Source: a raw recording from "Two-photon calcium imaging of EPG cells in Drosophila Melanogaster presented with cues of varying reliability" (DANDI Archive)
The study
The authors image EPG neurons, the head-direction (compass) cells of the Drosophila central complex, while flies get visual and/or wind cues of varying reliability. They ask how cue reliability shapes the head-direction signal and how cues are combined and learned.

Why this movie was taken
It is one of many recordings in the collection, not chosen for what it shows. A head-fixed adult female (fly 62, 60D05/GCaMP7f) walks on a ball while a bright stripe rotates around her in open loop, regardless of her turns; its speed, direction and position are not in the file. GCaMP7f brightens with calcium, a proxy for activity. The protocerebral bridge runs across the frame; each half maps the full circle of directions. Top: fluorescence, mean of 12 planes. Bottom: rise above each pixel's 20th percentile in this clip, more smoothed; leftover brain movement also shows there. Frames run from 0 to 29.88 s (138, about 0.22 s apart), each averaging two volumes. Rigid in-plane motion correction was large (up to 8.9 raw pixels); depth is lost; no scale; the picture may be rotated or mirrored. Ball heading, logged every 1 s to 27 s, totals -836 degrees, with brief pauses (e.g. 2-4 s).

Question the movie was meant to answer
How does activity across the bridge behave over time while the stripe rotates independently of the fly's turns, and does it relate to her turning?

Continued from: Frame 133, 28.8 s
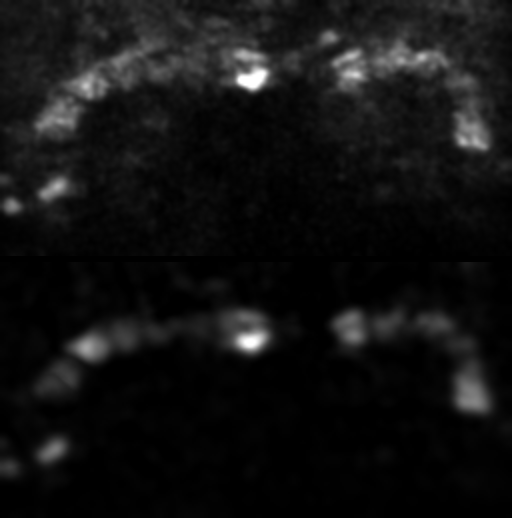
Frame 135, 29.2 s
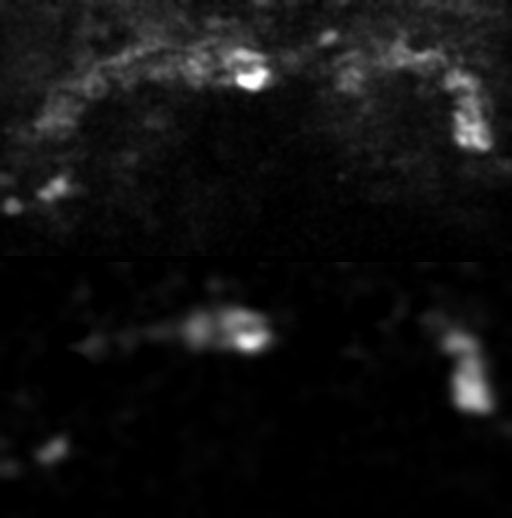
The compass selects the backward heading, so the forward one I saw growing at 28.8 s never takes over. By 29.0 s calcium drops steeply in the EPG terminals inward of one half's lateral end and in the second glomerulus outward from the midline in the other. By 29.2 s the second is silent and the first nearly so. Such a quick, matched loss implies that firing stopped abruptly, as expected if shared inhibition shut these neurons down.

The far lateral end strengthens with the glomeruli inward of it, while in the opposite half terminals just outside the midline patch gain calcium. The winner therefore grows as the rest fades, arguing against a lasting rise in excitability as the cause of the earlier spread. The mid-half terminals that a forward sweep would cross dim instead of lighting up, so the choice looks like selection between two coexisting headings more than movement of one bump forward.

Nearly steady spots beside the lateral end argue against brain motion. Neither stripe nor turning is logged here.

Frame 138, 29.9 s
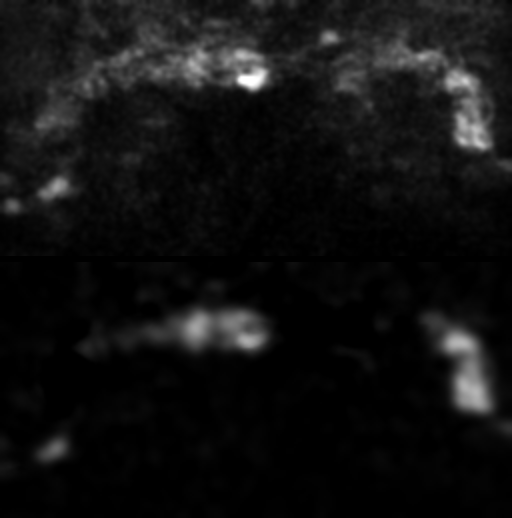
The compass bump takes a further, smaller backward step, so the heading selected at 29.2 s is already shifting. EPG terminals just outside the midline patch brighten steadily, and their outer neighbour gains slightly. In the opposite half, glomeruli inward of the far lateral end strengthen to rival that end, which dims only slightly. Both copies move the same way by less than one glomerulus while the rest of the bridge stays quiet, as expected of a single bump sliding as EPG neurons recruit their ring neighbours.

The compact part of the midline patch dims as nearby terminals brighten, and the spots beside the first lateral end fade a little. Both were strong while that lateral end was active, so this probably reflects slow clearance of calcium in its neurons; other tissue is steady, making brain motion an unlikely cause of the step.

With neither turning nor stripe position logged here, the clip ends without showing which one the compass follows.

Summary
EPG compass neurons represent heading as one bump of activity on the ellipsoid-body ring, copied into each half of the bridge. From other work, self-motion signals move the bump, visual input pulls it toward landmarks, and shared inhibition keeps it single. GCaMP7f shows matched copies at most times, but the bump was often unstable. It began with lateral-end terminals paired with near-midline terminals, backed weakly across the wrap-around at 2.6-4.1 s while the fly stood still, stepped forward at 5.5-6.1 s, slipped back at 7.2-7.6 s and advanced to 9.6 s. At 10.5 s the starting heading ignited again, and by 12.6 s it had won. From 15 to 18.5 s a forward and a backward rival alternated, each moving further from that heading, and by 19.6 s activity filled the territory between them. It narrowed mid-half and edged backward by 22.2 s; then the lateral-midline heading ignited once more and won by about 24.4 s. The bump slid backward by 27.0 s, met a brief rival at 28.8 s and was still moving backward at 29.9 s.

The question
The movie answers it partly. Paired bumps hold, slide, split and hand over, with single-bump periods (12.6, 24.9, 29.9 s) separated by spread or dual states (10.5, 17.0, 22.7 s). Turning alone does not explain this. The bump moved or changed place when the ball logged almost no net turn (2.6-4.1, about 10.3, 17.2-17.7 and 22.2-22.7 s), it held still while she turned about 100 degrees (11-14 s), and second-by-second shifts of the decoded heading do not correlate with her turns. Quick left-right turns within a second are not excluded. Turning may still contribute: the forward advance at 5-9 s accompanied her fastest turning. The pattern recurs about every 11.5 s, close to one turn at her mean speed (31 degrees per second), but only two cycles fit, and a stripe circling at that rate would look the same. In another fly of this dataset a bump circled every 1.9 s through ten seconds of near stillness, so a rotating stripe alone can probably drive it. Which cue leads here stays open, because stripe position is missing.

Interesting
Two headings can coexist, with dimmer terminals between them, before one wins (9.6 s, 22.7-24.4 s). This could be a displaced input igniting a new bump instead of dragging the old one; in models this happens beyond about 90 degrees (PMC9286743), and the 22.5 s handover spans more than that. I am moderately sure of coexistence, less of the mechanism; two-volume averaging and GCaMP decay can mimic it. Faster imaging with abrupt stripe jumps, with and without ring-neuron inhibition, would test this.

Forward and backward rivals alternated every 1.3-1.5 s from 15 to 18.5 s, one rising as the other fell. This might reflect cue conflict, or quick left-right turns. Confidence is low after so few cycles. Compare bump motion with high-rate ball data, in darkness and with the stripe rotating.

Compact spots beside the lateral end follow that end's terminals by about a second and outlast them (about 15 s), while other tissue near the bridge stays steady. They are probably cell bodies or neurites of those EPG neurons with slower calcium handling. The early loss of spots (0-2 s) may still be depth movement. Sparse labelling and a calcium-insensitive reference fluorophore would identify them and separate movement.

